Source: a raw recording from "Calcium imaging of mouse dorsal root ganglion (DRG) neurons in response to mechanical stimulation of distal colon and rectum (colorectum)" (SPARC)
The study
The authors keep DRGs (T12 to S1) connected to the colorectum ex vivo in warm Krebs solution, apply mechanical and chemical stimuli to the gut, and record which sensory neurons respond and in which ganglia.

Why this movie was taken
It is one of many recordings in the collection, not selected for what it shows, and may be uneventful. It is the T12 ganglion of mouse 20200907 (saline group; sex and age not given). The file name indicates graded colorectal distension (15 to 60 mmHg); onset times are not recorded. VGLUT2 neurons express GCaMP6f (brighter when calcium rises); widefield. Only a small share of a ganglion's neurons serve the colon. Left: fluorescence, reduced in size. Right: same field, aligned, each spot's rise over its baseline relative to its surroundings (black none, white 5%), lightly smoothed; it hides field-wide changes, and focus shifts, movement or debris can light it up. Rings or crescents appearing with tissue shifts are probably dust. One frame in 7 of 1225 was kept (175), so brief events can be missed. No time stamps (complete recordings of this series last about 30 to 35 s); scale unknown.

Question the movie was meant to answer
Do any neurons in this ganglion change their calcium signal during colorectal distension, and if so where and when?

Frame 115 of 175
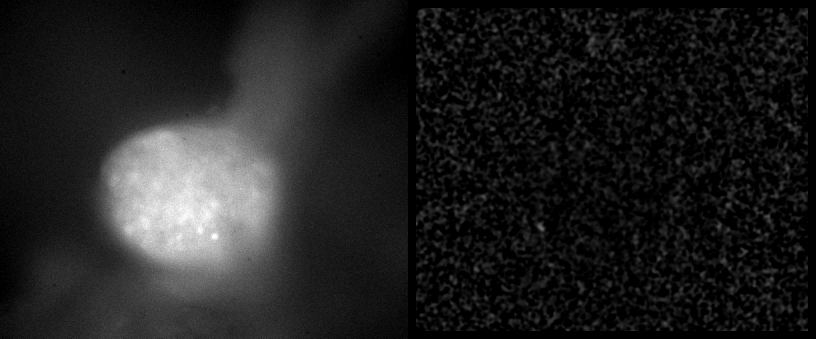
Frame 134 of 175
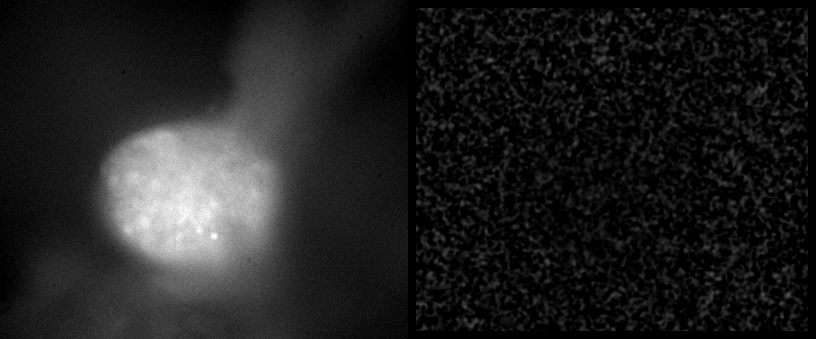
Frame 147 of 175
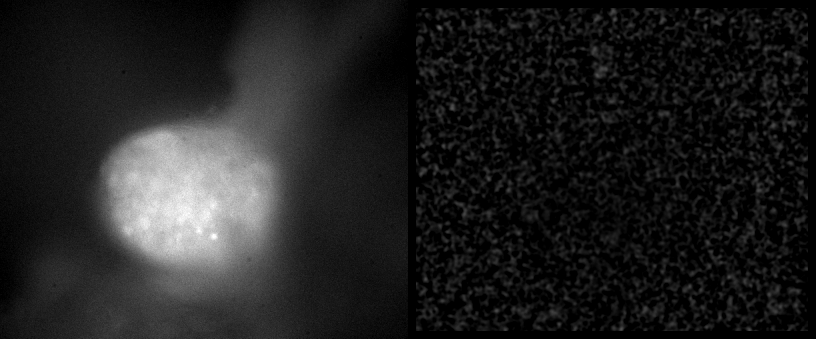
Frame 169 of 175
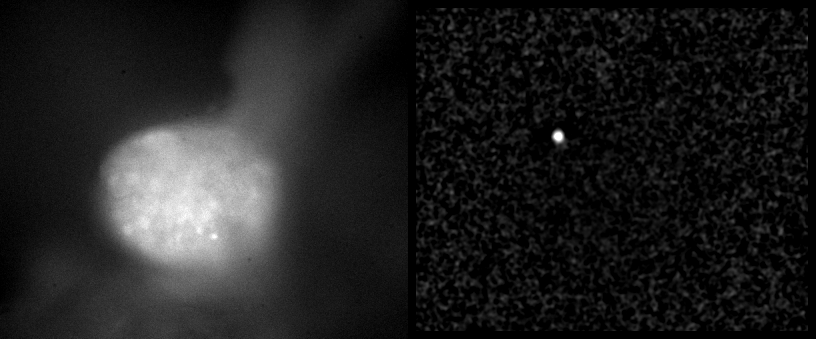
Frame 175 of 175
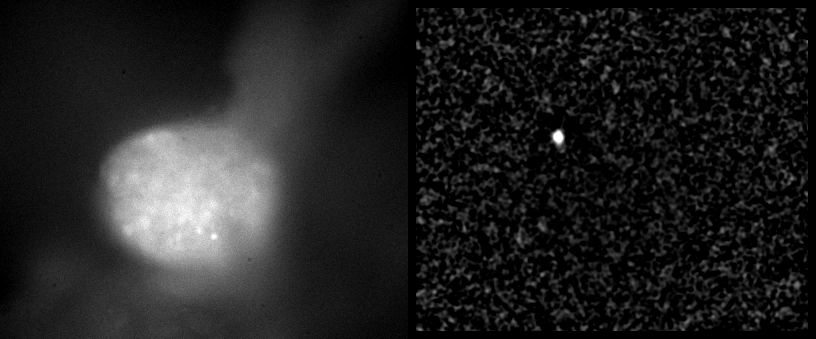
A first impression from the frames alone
One late, strong, two-phase calcium response in a T12 VGLUT2 neuron that is still high when recording stops. Seen: the spot is absent through frame 140, faint near 143-147, clear at 150, bright at 155, much weaker at 160, bright again at 165 and strongest from 169 to 175. It stays compact and fixed. Known: GCaMP6f fades within a second or two once spiking slows, so the second climb needs renewed calcium entry. Inference: this is the best candidate for a distension-recruited, high-threshold splanchnic afferent, because it is silent for most of the recording, adapts and is then driven harder. Spontaneous volleys or input from a non-colonic target are not excluded, since pressure times and recovery are missing.

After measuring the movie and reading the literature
A late nerve-cell signal after distension apparently ended
One sensory neuron in a mouse ganglion really does light up late in the recording, but tiny tissue shifts that seem to mark each colon stretch suggest it starts a few seconds after the last stretch was released, so it is probably unprompted firing or an after-effect rather than a direct response to strong stretch.

There is no pressure log, no stimulus-free run of this cell and no footage after it rises, so what drives it is untested. What can be said concerns one cell, one episode, one movie.

The episode is real. In the deposited fluorescence, not only the processed panel, a soma-sized spot near the upper left margin is flat for most of the movie, shows a faint foot from frame 143, rises clearly from 149, dips at 157 and 160-161, then climbs to about 17-22% above baseline at the end. About 400 other places stay within 1%, and motion correction changes nothing. Keeping one frame in seven may exaggerate the dips but cannot create the rise.

The proposed high-threshold response is not supported. The ganglion is pulled by a fraction of a pixel in four epochs, about frames 8-32, 41-64, 74-97 and 106-129, then rests to the end. The same four-step model explains 80-88% of drift-corrected motion in 4 of 4 distension movies, one with a later start, against 50% and 27% in two shear movies. The published protocol is four 5-s steps driven by the camera program. Reading each epoch as a step gives a 35.7-s recording, close to the stated length. The neuron then responds in 0 of 4 epochs and starts about 3-4 s after release.

That clock is an inference with weak points. No neuron free of motion follows all four epochs in any movie, so polarity is not confirmed by cells. A reversed fit still scores 0.73-0.76 in two movies, displacement does not grow strictly, and at the published 50 frames/s the steps would be shorter than 5 s. I therefore leave 10% for direct recruitment.

Unprompted firing is the leading account (58%). Among nine other strong, long episodes in four movies, seven were already under way before the first apparent stimulus edge, and spontaneous DRG events of about 6 s are published. Two of the nine do not fit that pattern, and early activity could be left over from previous stimuli. A delayed response to release, such as a rebound contraction, is the main rival (25%); whole splanchnic firing is reported to return to baseline when distension ends, and the earlier gaps were too short to test the delay. The cell did not respond in Lyr2, another focal plane.

A weaker cell at the lower left fires mostly in epochs 3-4 (p=0.006, chosen post hoc; p=0.18 for all four) and again at 166 and 175. It is the better, but unproven, distension candidate.

The source text read does not describe this event; its figures were not viewable. The useful product is the motion-derived clock, to be checked against the valve log.

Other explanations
1. Delayed post-distension response (after-discharge, rebound contraction, emptying of the gut), about 25%. For: starts seconds after the largest step and grows. Against: 1 event in 1 cell, 0 of 3 after the earlier steps (weak test: gaps of 8-9 frames are shorter than the 13-20 frame delay); no new tissue movement with the rise.
2. High-threshold afferent directly recruited by distension (first reader), about 10%. For: late, silent early; the clock's polarity is not proven. Against: 0 of 4 displaced epochs evoke it, including the largest (0.78% against 0.70% in the gap before). It needs the long rest phase to be the pressure hold: short steps of about 8 frames and a last one of over 46, against the published equal 5-s steps.
3. Focus or motion artefact, about 3%. For: position correlation 0.58. Against: no spot at the same position in 131-142 and earlier gaps; neighbours unchanged; motion terms change nothing.
4. Light damage, dying cell or debris, about 4%. For: the final climb does not recover on film. Against: partial recoveries at 157 and 160-161, fixed soma-sized shape. Not fully excluded.
Unresolved: the fall 9.3 to 4.4% in one kept frame (about 0.2 s if the clock is right) is fast beside the 1.31-s single-spike transients in the source paper; single dips may partly be noise, so 'two volleys' is not established.

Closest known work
Nearest: PMC6625980 (opened by passages): spontaneous DRG GCaMP6s events lasting 5.8 s in 14.1% of cells awake and 4.3% anaesthetised, about 3% in vitro cited. Same kind of unprompted event; differs in L4, in vivo, GCaMP6s. Left as new: only one more instance, in an ex vivo T12 ganglion attached to the colorectum, and its timing after the inferred last step.
PMC7991386 (opened): same preparation, indicator, ganglia and protocol; distension-evoked classes; no rise after release described in the text read.
PMC6513768 (opened by passages): L5-S1 version, 791 afferents, 15-60 mmHg, 5 s each; passages read describe responses to the steps; not T12.
PMC6971316 (opened by passages): mouse splanchnic nerve firing is raised during phasic distension and returns to baseline when it ends. Differs from this cell; whole-nerve, 80 mmHg.
PMC3791392 (opened by passages): ongoing calcium discharge in colon afferent endings under maintained stretch; endings, not somata.
PMC13254814 (opened by search words only): bladder afferents; nothing relevant found. PMC6288476 (not opened): review of colon afferents.

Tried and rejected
Saturation, drift, bleaching and frame repeats as causes. Motion regression. Random sites. Lyr2 as a simultaneous second plane: dust sits at nearly the same pixels and the late signal is absent even with wider templates, so probably a separate run; if simultaneous, the lack of a blurred signal would count against a bright cell. First splits of 20200206 and 20200616 were wrong (stacked panels) and were redone, with 20200623 split correctly. Many ganglion-edge traces in other movies follow motion (correlation 0.82-0.97) and were not counted as responses. Two cells that go against a purely 'unprompted' picture: in L1 20200827 one cell is high at 1-58, silent in epoch 3 and most of 4, and returns at 124, about 5 frames before release; in T12 20200206 one rises at 119, near the end of epoch 3. Neither repeats a delay like this one. Post-hoc thresholds were used for the 9-cell count. Searches for post-distension firing found no match in titles and abstracts; open-access only.

